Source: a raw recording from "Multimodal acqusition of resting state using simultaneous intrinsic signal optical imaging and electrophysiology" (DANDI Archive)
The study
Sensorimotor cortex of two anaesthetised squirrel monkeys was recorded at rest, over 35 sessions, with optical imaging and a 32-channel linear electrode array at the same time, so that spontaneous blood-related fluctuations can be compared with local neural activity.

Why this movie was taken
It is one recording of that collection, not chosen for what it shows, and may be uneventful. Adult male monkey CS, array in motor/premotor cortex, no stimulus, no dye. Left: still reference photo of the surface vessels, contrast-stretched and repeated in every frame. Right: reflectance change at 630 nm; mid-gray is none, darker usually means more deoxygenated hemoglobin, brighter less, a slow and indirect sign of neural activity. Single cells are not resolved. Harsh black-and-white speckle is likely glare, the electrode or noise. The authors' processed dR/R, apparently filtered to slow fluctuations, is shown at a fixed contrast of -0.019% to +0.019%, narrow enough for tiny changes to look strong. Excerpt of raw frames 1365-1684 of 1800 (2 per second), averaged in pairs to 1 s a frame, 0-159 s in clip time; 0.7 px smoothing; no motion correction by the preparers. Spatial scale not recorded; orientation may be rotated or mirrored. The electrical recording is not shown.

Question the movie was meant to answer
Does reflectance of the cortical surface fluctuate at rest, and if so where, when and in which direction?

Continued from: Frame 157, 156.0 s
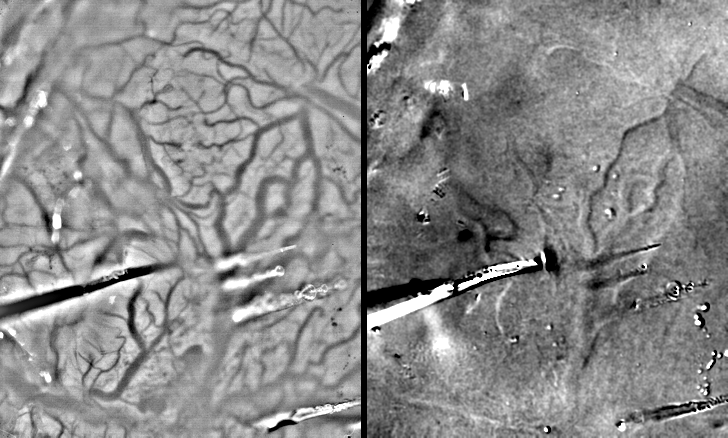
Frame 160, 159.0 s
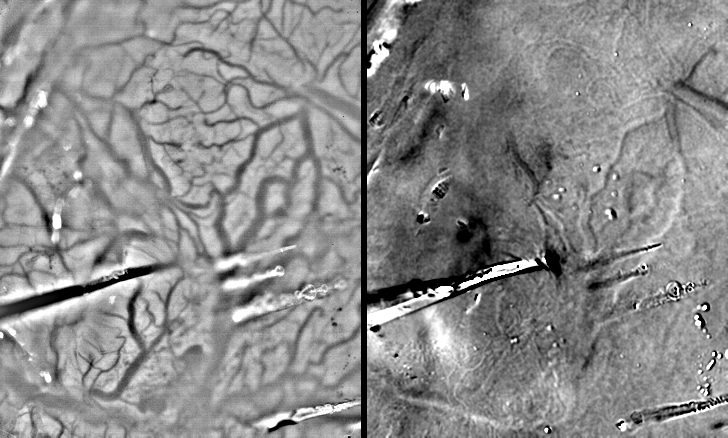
Above the electrode the two crossing vessels part again: the dark limbs fade between 157 and 159 s while the hooked vessel darkens along its arch and shaft-side part beside the compact spot. The surrounding tissue is dark too, so blood volume or deoxyhemoglobin may be rising in nearby capillaries. However, the paired-edge displacement pattern and the tip shadow now reach their strongest of the clip, so I would not read this as a clean passage from vessels to tissue.

The forked vessel darkens along its upper arm from 157 s, consistent with dilation or lower saturation, but its limbs near the tip carry paired bright and dark lines that show displacement. The right-edge vessel darkens further as the descending branches lose their darkness. The bright signals in the upper vessel and the vessel below the shaft fade almost away.

Reflectance therefore does fluctuate at rest, recurrently and in both directions, mainly along vessels. No single period fits, and the processing keeps only slow fluctuations around a field average of zero, so field-wide swings cannot be seen. Neural, vasomotor and movement causes remain unseparated.

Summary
In the cortex, neurons and astrocytes consume oxygen while arterioles set inflow; deoxyhemoglobin and blood volume in capillaries and pial vessels then shape 630 nm reflectance. At rest, this vascular bed never settled for long. Above the electrode, two vessels appear to cross. The limbs of one went from bright at 0-6 s to dark by 10-12 s, were strongly dark at 117-124 s, strongly bright at 134-148 s and dark again by 153 s; the hooked vessel that crosses it kept its own timing, often with the opposite sign, as at 33, 40, 105 and 146 s. The upper-right branches swung in opposite directions at 20-27 s, but brightened together with the trunk by 81 s, after near-quiet at 71 s. Upper-centre tissue darkened broadly near 27 and 81 s, and a crescent along the upper margin near 150 s, probably from capillary deoxyhemoglobin or blood volume. Paired edges show displacement of the cortex near 30, 91, 114 and 159 s, so the swings around those times, including the reversal at 92-97 s, are partly movement. The forked vessel was dark at 20, 54 and 87 s, but that spacing did not continue.

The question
The movie answers this partly. Yes, reflectance fluctuates without a stimulus, repeatedly and in both directions. The clearest sites are surface vessels: the right-edge vessel's upper border is dark at 0 s, bright at 27 s, dark at 61 s and dark again at 159 s; the thin vessel below the shaft darkens at 61 s and brightens at 137-140 s. Tissue changes are broader and weaker, as in upper-centre tissue at 27 s. Swings take several seconds to tens of seconds, without one reliable period. Two limits come from the processing. Almost all remaining fluctuation lies between 0.01 and 0.1 Hz, so this timescale is largely set by filtering. The signal also averages to zero over the field in every frame, so a uniform swing cannot be seen, and some opposition between areas is forced; removing a global signal is known to create false anticorrelation (PMC4923135). Changes in the trunk, the fork's lower limbs, near the tip and at upper left are least secure. Neural origin cannot be judged without the electrical recording.

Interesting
1. Two vessels that cross above the electrode fluctuate independently: over the clip their signals are uncorrelated, and about half the time that both are strong they have opposite signs. Neither movement of the shaft nor a shadow over both would do this, and the shaft's contrast does not track the signal there. One may be an artery and one a vein, or their tone may be set separately. Moderate confidence in two vessels, low in the cause; identify them by flow direction and a second wavelength, and measure their diameters.

2. The bent vessel's limbs change within about 2-3 s of each other, but not in a fixed order: the lower limb leads at 0-3 and 150-152 s, the upper limb at 129-130 s. Spreading wall tone could explain such spread; slow hemoglobin waves in human cortex travel at about 0.5 mm/s (PMC6099526), but no scale is recorded to compare. Moderate confidence in the timing, low in the cause; add a scale and red-cell speed after motion correction.

3. Neighbouring upper-right branches are opposed at 20 s, dark together at 48 s and bright together by 81 s. Local vessel tone may alternate with a shared drive such as blood pressure. Moderate confidence in the pattern, low in the mechanism; keep the field average, add a wavelength where oxy- and deoxyhemoglobin absorb equally to isolate volume, and compare phases with blood pressure and local neural activity.

